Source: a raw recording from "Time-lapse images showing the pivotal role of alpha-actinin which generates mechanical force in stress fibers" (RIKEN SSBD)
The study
The authors reduce the actin crosslinker alpha-actinin in mouse C2C12 myoblasts with an shRNA against all four isoforms (a knockdown, not a knockout) and compare them with cells expressing a non-targeting shRNA. The collection holds confocal time-lapse of stress fibers, FRAP of GFP-actin, and phase-contrast migration movies on glass or 2.3 kPa polyacrylamide gel.

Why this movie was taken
It is one of several recordings for a single-cell migration assay, here knockdown cells seeded sparsely on fibronectin-coated glass and grown overnight. It is a single grey panel of phase contrast (Nikon BioStation IM, 37 C, 5% CO2), with no fluorescence, so no protein is labelled. There are 25 frames, 10 min apart, from 0 to 240 min; 0.441 µm per pixel, field 353 x 265 µm. No stimulus or drug is recorded. Seven focal planes 2 µm apart were taken; the sharpest overall is shown throughout. Contrast is fixed, so bright halos may clip, and drift and background are uncorrected. Whole-field brightness changes are probably instrumental, and stationary blurred rings or shading probably out-of-focus material or optics (both inferred). It was not chosen for its content and may be uneventful.

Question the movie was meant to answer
How do alpha-actinin knockdown cells on glass behave over 4 h, in shape and position, for comparison with control cells and with the softer gel?

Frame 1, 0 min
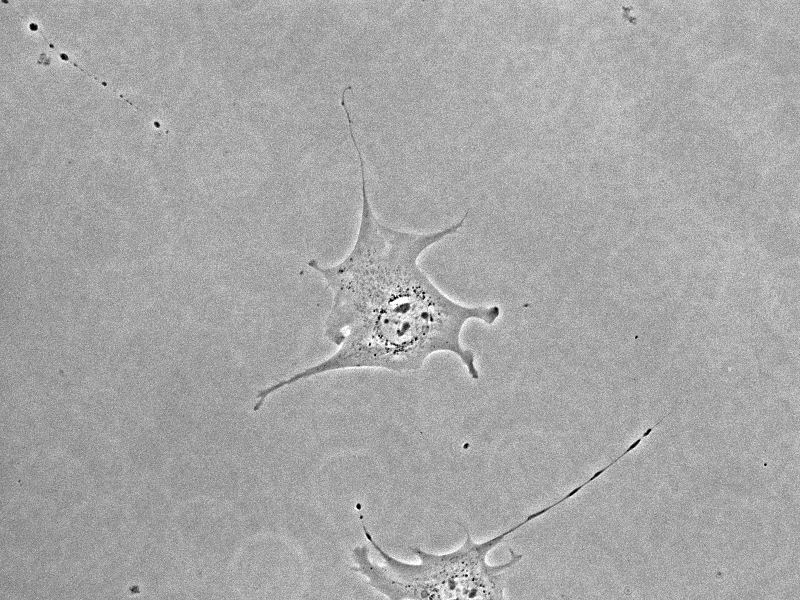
C2C12 myoblasts crawl by pushing out actin-rich protrusions, gripping fibronectin through integrin adhesions, pulling with myosin II, and releasing the rear. Alpha-actinin normally crosslinks actin filaments in stress fibers and helps couple them to adhesions, so its reduction might alter how cells organise tension, hold a front, or let go behind. This movie tests the outcome on stiff glass, through shape and position alone.

The central cell is well spread but has no single dominant front. It holds onto the glass through about half a dozen arms pointing in different directions, and the smoothly concave edges between them suggest a cortex under tension, pinned at the tips. Contractility therefore probably persists despite the knockdown; in mouse lung fibroblasts, losing the alpha-actinin-4 isoform even raised traction force, with more protrusions and no main lamellipod (PMC2978680). The thin upper process, almost 50 µm long, could be an undetached tail. The flat nucleus shows several dense nucleoli and is ringed by dark granules, probably vesicles or lipid droplets, as in a living interphase cell.

The neighbour, cut off by the field edge, bears a beaded process roughly 100 µm long. Such beading is common in stretched, thinning processes, including retraction tails. A separate row of beads far from either cell body is probably a similar process or its remnant. One frame cannot establish direction of travel, nor attribute these shapes to the knockdown without controls.

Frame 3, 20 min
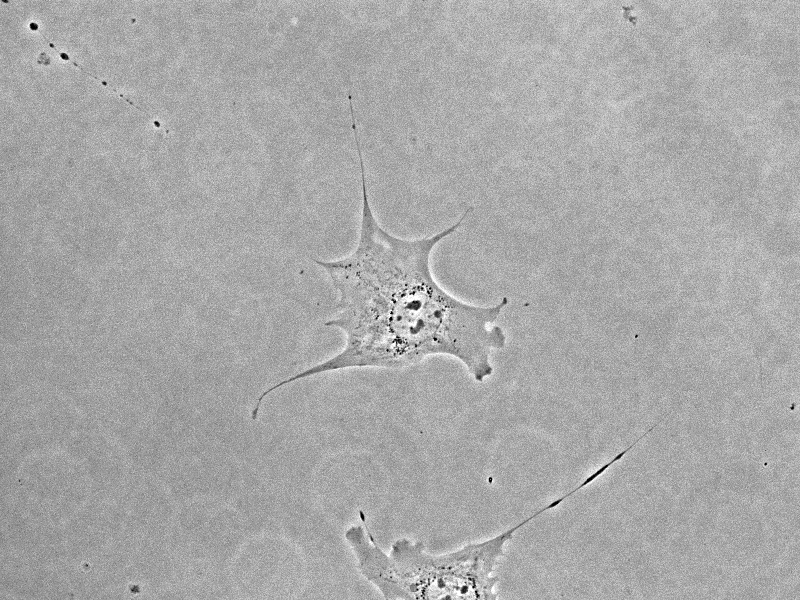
The central cell is starting to polarise, building a front on the side where two short arms stood apart. Within 10 min it filled the gap between them with a thin sheet, which by 20 min carries a dark, bright-rimmed fold, probably a ruffle driven by Arp2/3-dependent actin assembly. The nucleus moved about 5 µm the same way. The knockdown therefore has not blocked protrusion here, though whether this front will last is unknown.

The opposite side gave ground: its small protrusion withdrew, leaving deeper concave edges, and the lower arm thinned while its tip stayed nearly in place. The upper process lost its hooked end and straightened, consistent with continued pulling against adhesions that still hold.

In the neighbour, dark swellings along the long process shifted toward the cell body and became fewer, probably by merging as cytoplasm drains back, while the far end stayed attached. Its shorter tail also retracted. The distant bead row did not move, favouring an abandoned remnant.

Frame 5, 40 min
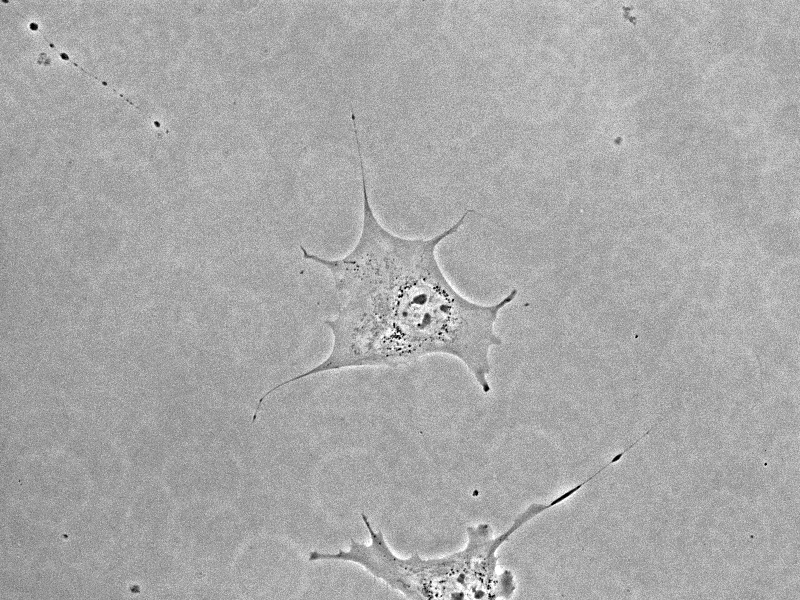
The central cell did not keep the front suggested at 20 min: its ruffle was gone by 30 min, and the edge between the two arms drew inward while both dark tips edged outward. Sheet-building by branched actin has probably given way locally to contraction between adhesive arms, although loss of grip beneath the sheet would look similar. The nucleus still moved another 4-5 µm that way, and the upper process shortened steadily by about 10 µm, as expected of a releasing tail. However, an arm on the opposite side lengthened by about 10 µm, so my earlier "starting to polarise" was premature.

The neighbour switches protrusions faster. A broad lobe pushed out by 30 min, then narrowed to a spike as a separate arm grew about 20 µm in 10 min. Along its long process, the main swelling travelled some 17 µm bodyward while the outer bead and far end held, supporting cytoplasmic drainage. The process base flattened into a sheet, perhaps respreading.

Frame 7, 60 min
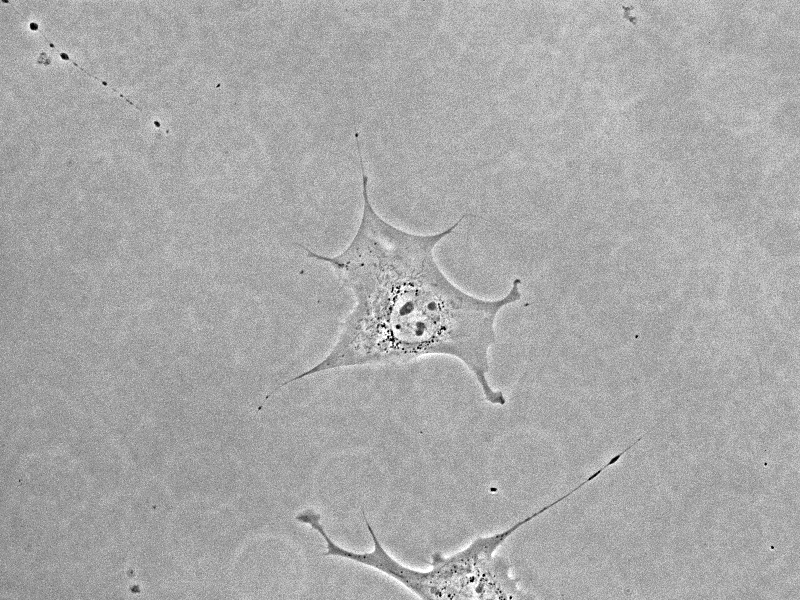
The central cell is now giving up ground on the side opposite its failed front, while one arm on the former front side gains ground. The edge between its two opposite-side arms caved in by about 12 µm, and the small spike there disappeared. The lower process drew in by roughly 5 µm. The bead that marks the end of the upper process came in by about 8 µm, but a faint thread remains beyond it, so cytoplasm is probably withdrawing at least partly from a strand that still grips, rather than the whole tail letting go. Meanwhile one dark arm tip advanced about 9 µm and flattened into a small foot, which suggests local actin assembly with fresh grip. The nucleus, however, reversed by about 5 µm and turned roughly 20°, judging from its nucleoli. Unbalanced cytoskeletal pulling could do this, so its earlier shift was not sustained translocation.

The neighbour broadened one arm into a fan, then redirected it as a paddle-tipped branch. Its process base narrowed again, so respreading did not last. The inner swelling shrank and its remnant moved outward after 50 min, so drainage is not simply bodyward.

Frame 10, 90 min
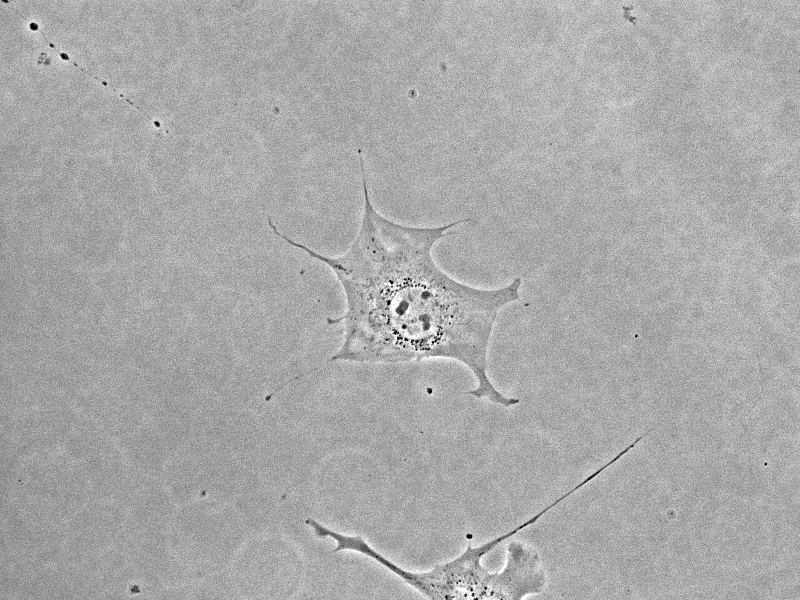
The central cell is exchanging one arm for another on the same side rather than choosing a direction. Its lower process drained to a faint thread whose tip crept in only about 6 µm, leaving a blunt corner on the body. The probable cause is cytoplasm withdrawing from a site that still grips. Meanwhile the next arm grew about 17 µm and a small spike sprouted between them. The upper process seems to drain in the same way: its end bead came in a further 7 µm, while at 70-80 min a faint thread still ran outward beyond it. The foot on the former front side gained about 6 µm and forked. The nucleus turned roughly another 20°, mostly after 80 min, but moved only about 2 µm, so these pulls nearly cancel in position.

The neighbour sent a thick bulge about 19 µm outward along its long process by 70 min. The bulge thinned by 80 min, and by 90 min the dark swellings had dispersed into a smoother shaft. This two-way traffic weakens my reading of a simply draining tail. A broad lamella then appeared beside the process base within 10 min, so rapid sheet-building remains possible despite knockdown.

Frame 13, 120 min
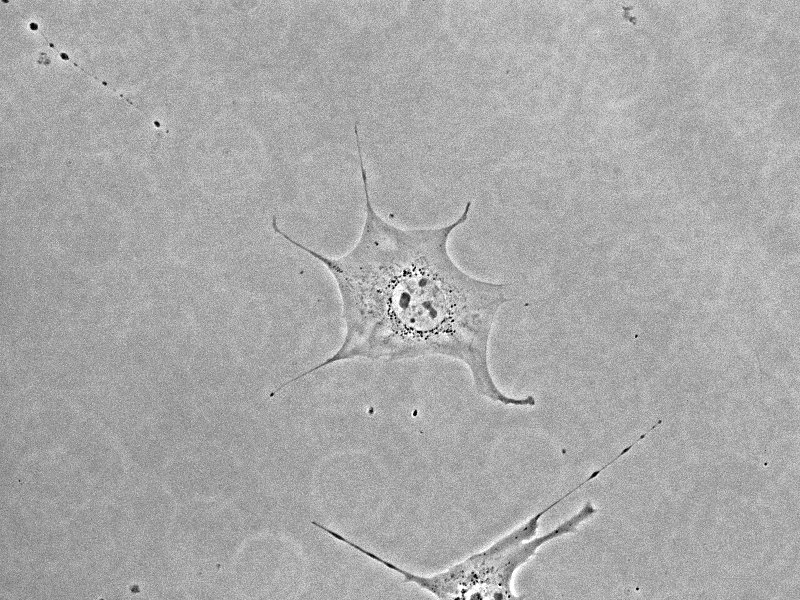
The neighbour now behaves as if its long process leads. Its new lamella reached about 35 µm forward alongside that process, narrowing from a ruffled fan at 100 min to a slim arm by 120 min. Cytoplasm filled the process base into a broad cone, and the tip gained about 8 µm. Part of the nucleus came into clear view by 120 min, so the perinuclear region seems to follow, though the field edge cuts it. Beads re-formed on this extending process, so beading does not by itself mark retraction. Behind, the paddle-tipped branch collapsed to a thin beaded strand whose tip stayed nearly fixed, probably still gripping.

The central cell again reverses arms without choosing a front. Its upper process extended by about 15 µm after 100 min, perhaps by cytoplasm refilling the faint thread left beyond its bead, so it was not simply a releasing tail. The drained lower thread refilled while its tip held, the small spike vanished, and the foot lost its fork but advanced about 8 µm. An adjacent arm faded and withdrew. The nucleus moved about 5 µm toward the upper edge and turned about 15° by 120 min.

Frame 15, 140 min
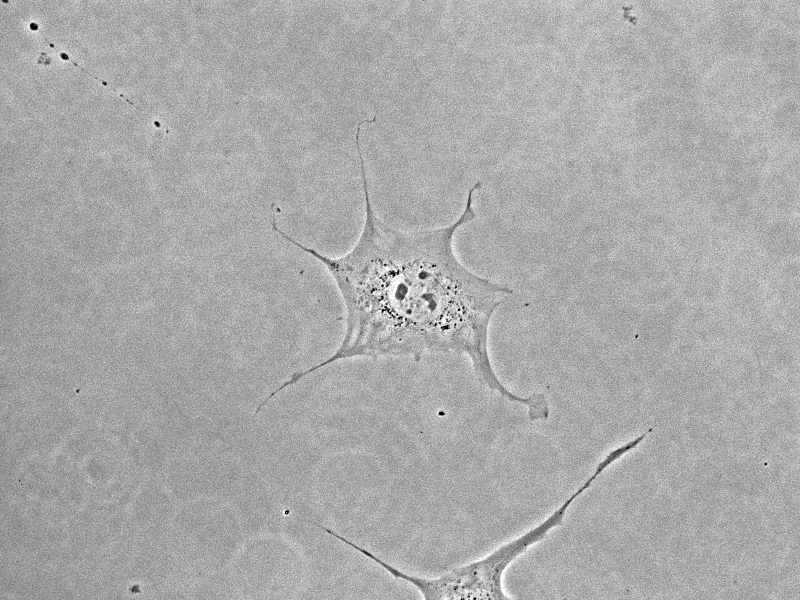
The neighbour merged its two competing fronts into one. By 130 min the sheet between its long process and the parallel arm had filled in except for a small hole, probably by lateral actin-driven spreading, while the process base advanced roughly 30 µm. By 140 min the hole and separate arm were gone, and the distal shaft had thickened. The tip nevertheless slipped back about 5 µm, and the nucleus, partly visible at 120 min, is no longer identifiable in the field, so the cell body did not keep following this process.

The central cell now extends on several sides at once. Its foot opened into a thin pad, the lower process gained about 10 µm after 130 min, the arm at its upper corner also gained about 10 µm, and the upper process regained its hook. The nucleus moved another 3-4 µm toward the upper edge with little rotation, adding to a slow drift of about 10 µm that way since 60 min while the body outline stayed put. Small, repeated pulls in one direction can therefore shift the nucleus inside a cell that has no lasting front. Its granule ring loosened sideways, possibly by microtubule-based transport, though a focus change could contribute. Stripes converging on the lower process may be tensed folds or actin bundles, which phase contrast cannot distinguish.

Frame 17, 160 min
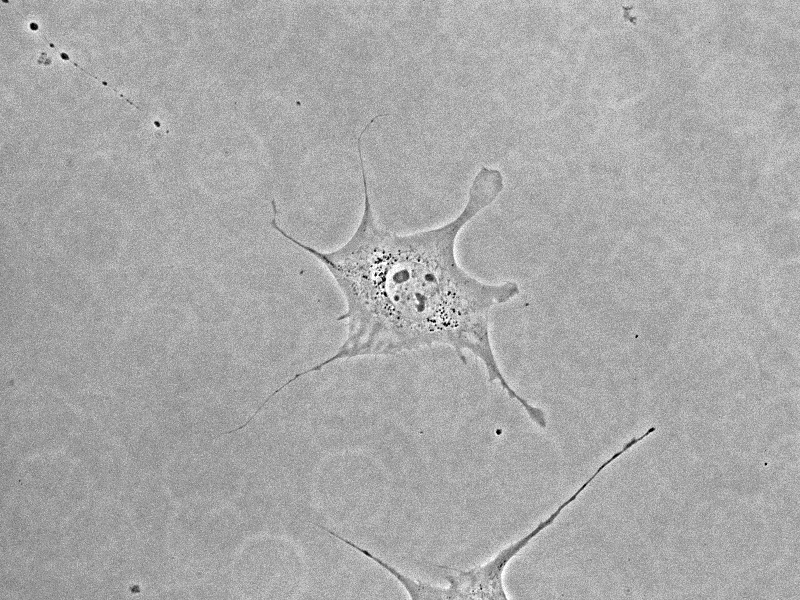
The central cell opens a new sheet on an arm tip while its neighbour's merged front narrows again. In the central cell the arm at the upper corner becomes a paddle by 150 min, then widens to about 14 µm, probably by branched actin assembly on fresh adhesions. The adjacent side arm blunts into a smaller lobe. The foot competes less well: it advances about 4 µm by 150 min, then its pad and shaft narrow. The lower process lengthens by about 20 µm but thins into a thread, so it gains reach without much cytoplasm.

The nucleus reverses its rotation. It had turned by about 70° in one sense up to 110 min and then paused; it now turns roughly 35-40° back the other way, while the granules gather on two opposite sides. A change of sense suggests that the balance of cytoskeletal pulls on the nucleus has flipped, rather than one steady torque persisting. It also moves about 3 µm, completing a slow drift of about 13 µm toward the upper edge since 60 min.

The neighbour's long process loses its broad cone and narrows to a dark, slightly knobbly strand while its tip holds, so the single front I described at 140 min was transient. Cytoplasm has probably drained bodyward from a still-gripping tip.

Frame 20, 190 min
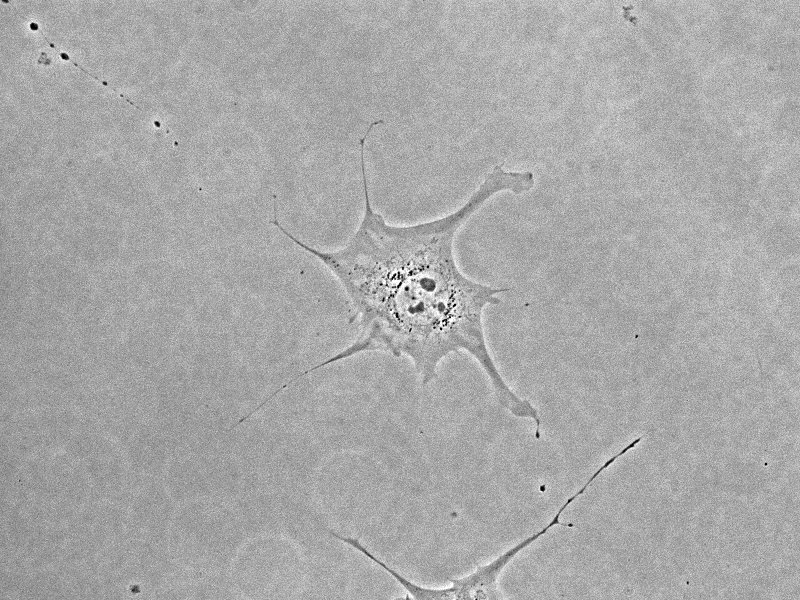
The central cell keeps testing new edges without committing to one. A lobe between its two upper processes appears only at 170 min, then the long-quiet edge between the lower process and the foot throws out a ruffled sheet about 9 µm deep by 180 min. By 190 min that sheet has narrowed to points, probably because branched actin growth outran stable adhesion. The upper-corner paddle fares better, ruffling and then extending about 13 µm sideways as its shaft broadens. The side lobe shrinks to spikes, and the lower process retracts by roughly 5-10 µm.

The nucleus turns roughly 60° in 30 min, faster than before and in the same sense as since 140 min, but this time also moves about 5 µm, partly toward the newly active lower edge, which ends its slow drift toward the upper edge. Given earlier reversals, this may not last.

The neighbour sprouts a lamella midway along its long process by 170 min, which becomes a side branch and collapses to a beaded spur by 190 min. The shaft is kinked there, suggesting the spur still grips under tension, while the tip has slipped back about 7 µm.

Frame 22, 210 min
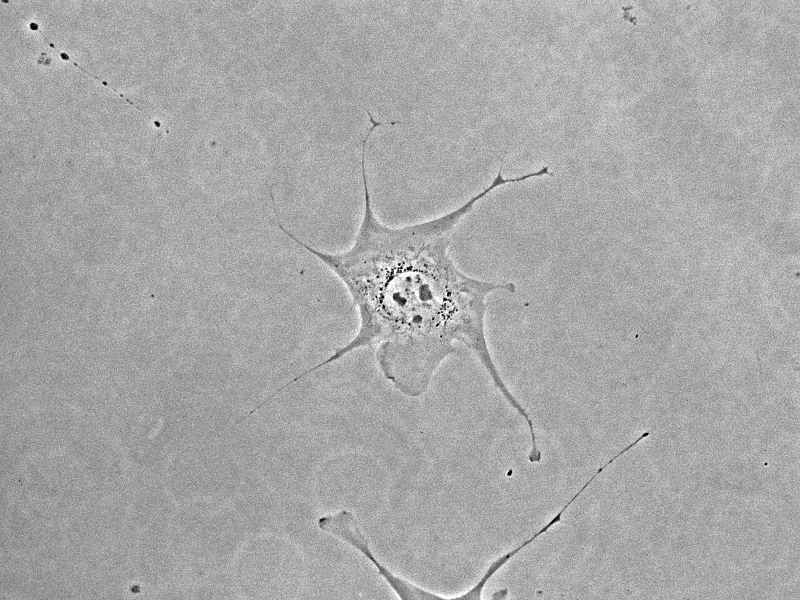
The central cell rebuilds a broad sheet on the lower edge where protrusion had just failed. The points there merged into a dark-tipped triangle by 200 min, then opened by 210 min into a lamella about 30 µm wide with a ruffled rim, probably through renewed branched actin assembly. The earlier retreat therefore did not end that site's activity. Meanwhile the upper-corner paddle, which I judged to fare better, collapsed to a forked thread even as its tip gained about 8 µm. The foot likewise advanced about 10 µm while its pad shrank, so both arms gained reach but lost sheet. The side edge regrew a hooked lobe by 200 min, which narrowed to a short arm by 210 min.

The nucleus turned another 50° or so in the same sense and moved about 5 µm sideways, not on toward the new lamella, so nuclear movement still does not track protrusion.

The neighbour opened a fan on its opposite arm while its body withdrew from the field. The spur on its long process was absorbed and the kink straightened, consistent with release of that side grip. The abandoned bead row has not changed, as expected of a remnant with no living cell attached.

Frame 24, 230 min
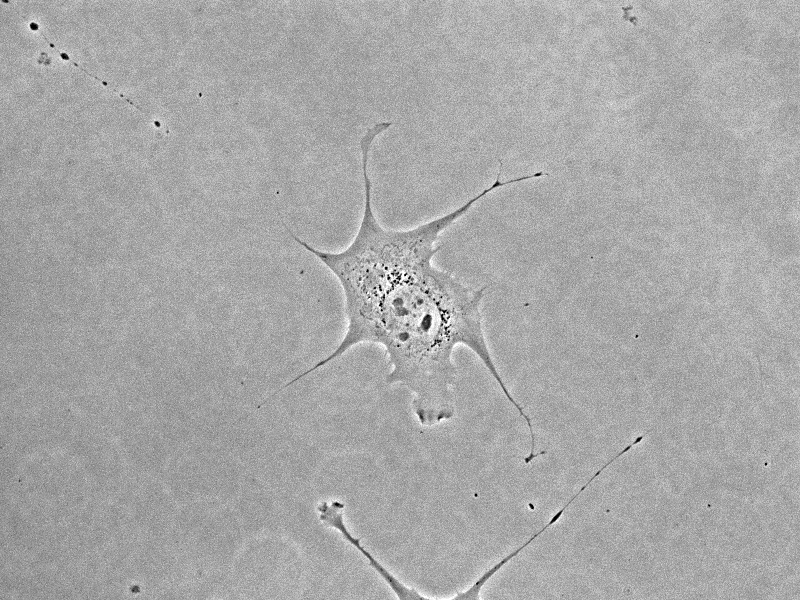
The central cell now carries its lower lamella and nucleus the same way. The sheet first split into two lobes about 35 µm across by 220 min. By 230 min its flanks had pulled into scallops and spikes while a narrower tongue, about 18 µm wide, advanced about 12 µm with a dark, ruffled rim. Branched actin assembly has probably become focused at one stretch of edge while contraction drew in the rest.

The nucleus followed by about 9 µm, mostly after 220 min, while turning another 40-45°. My statement that nuclear movement does not track protrusion therefore fails for this interval, though one step is not persistent migration. Rivals weakened: the side lobe withdrew about 13 µm, the lower process shortened about 11 µm, and the foot lost its pad. However, the upper process reopened from a thread into a curved blade, so polarity is incomplete.

The neighbour's fan collapsed by 220 min and its tip was ruffling again by 230 min, so failed edges can restart there too.

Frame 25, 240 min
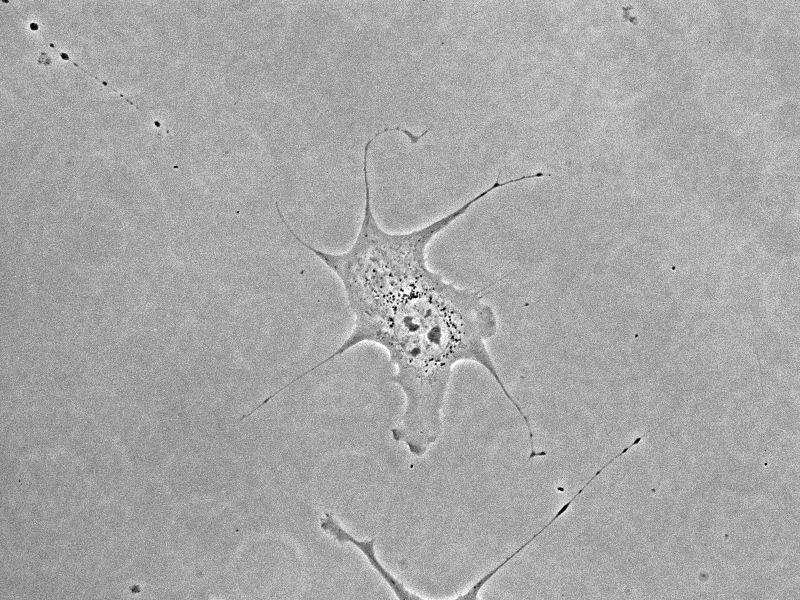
The central cell's lower front holds for another step, and the nucleus follows it again, making this its fastest directional movement so far, although its earlier drift toward the upper edge lasted longer. The tongue's ruffled tip advanced about 13 µm and its ragged flanks smoothed into a shaft roughly 18 µm wide, probably because branched actin assembly stays focused at the tip while adhesions hold. The nucleus moved another 8 µm or so, slightly toward the side edge, while rotation slowed to under 10° and turned slightly back, so pulling forces may now be less of a torque.

The rear body edge barely moved, however, so the nucleus is mainly shifting within the cell. Rivals also persist: the side edge reopened as a rounded, ruffled lobe about 14 µm tall, and a flanking thread lengthened about 9 µm. The upper process's blade drained to a curved thread, yet its small foot reached about 16 µm sideways. After 4 h, this cell shows vigorous protrusion but incomplete polarity and rear release; attributing that to the knockdown needs controls.

The neighbour's short arm sprouted a spur, while its long process's tip held.

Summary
A crawling myoblast must coordinate actin-driven protrusion, integrin grip, myosin pulling and rear release, and this cell ran these processes in several directions at once. From 0 to about 190 min the central cell swapped arms and sheets without keeping a front: an early ruffled sheet (20 min) was gone by 30 min, and a corner paddle (from 150 min) collapsed by 210 min. Concave edges pinned at arm tips persisted, so contractility and adhesion probably did too. Several arms drained to threads and some refilled. The nucleus drifted slowly, by about 13 µm, toward the upper edge between 60 and 160 min. From 210 min a lower-edge lamella narrowed into a tongue with a ruffled tip, and between 220 and 240 min the nucleus moved about 13 µm back toward it. The opposite edge barely moved in the last step and rival arms remained. The neighbour also switched protrusions quickly: its long process was beaded (0 min), broadened (140 min) and narrowed again (160 min), while its body withdrew from the field.

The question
The movie answers partly. It clearly shows one knockdown cell on glass that stayed spread and multi-armed (0, 60, 140, 190 and 240 min) and changed shape vigorously. Its nucleus ended only about 10 µm from its start after a path of roughly 60 µm, because a slow excursion one way was largely undone by a fast one back. Whether the tongue seen at 240 min begins true migration is unknown. The neighbour's position cannot be measured because the field edge cuts it. The multi-armed form fits mouse lung fibroblasts lacking only alpha-actinin-4, which made about twice as many protrusions without a main lamellipod, pulled harder and migrated more slowly (PMC2978680). The comparison with controls is not settled. In two control recordings from the same study, five nuclei ended roughly 7-50 µm from their starts, and another knockdown cell ended about 39 µm away, so the ranges overlap. A few cells cannot attribute these shapes to the knockdown, and the 2.3 kPa gel was not examined.

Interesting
1. The nucleus turned about 70° one way by 110 min, paused, then turned roughly 185° the other way from 140 to 230 min (fastest after 170 min) before stopping as it followed the tongue. Cytoskeletal forces may act as a torque whose sense can flip until polarity aligns them. The reversal is clear, but the link to polarity is tentative: control nuclei also turned, by up to about 100°. Track nucleoli in many control and knockdown cells, with nesprin or dynein disruption.

2. The lower process thinned and refilled while its tip stayed within about 10 µm from 60 to 130 min; only later did the tip reach out about 30 µm (160 min) and draw partly back. Long-lived tip adhesions may preserve an arm for reuse and hinder rear release. The early stability is clear, but its cause is not. Image paxillin and microtubules, and sever the shaft by laser.

3. Perinuclear granules changed from a ring (0 min) to two sides (140 min), and by 240 min many lay on the nuclear side away from the tongue. Organelles may reposition as the nucleus moves forward, or simply be left behind by it. I am least sure of this because focus could contribute. Label lysosomes, lipid droplets and the centrosome.

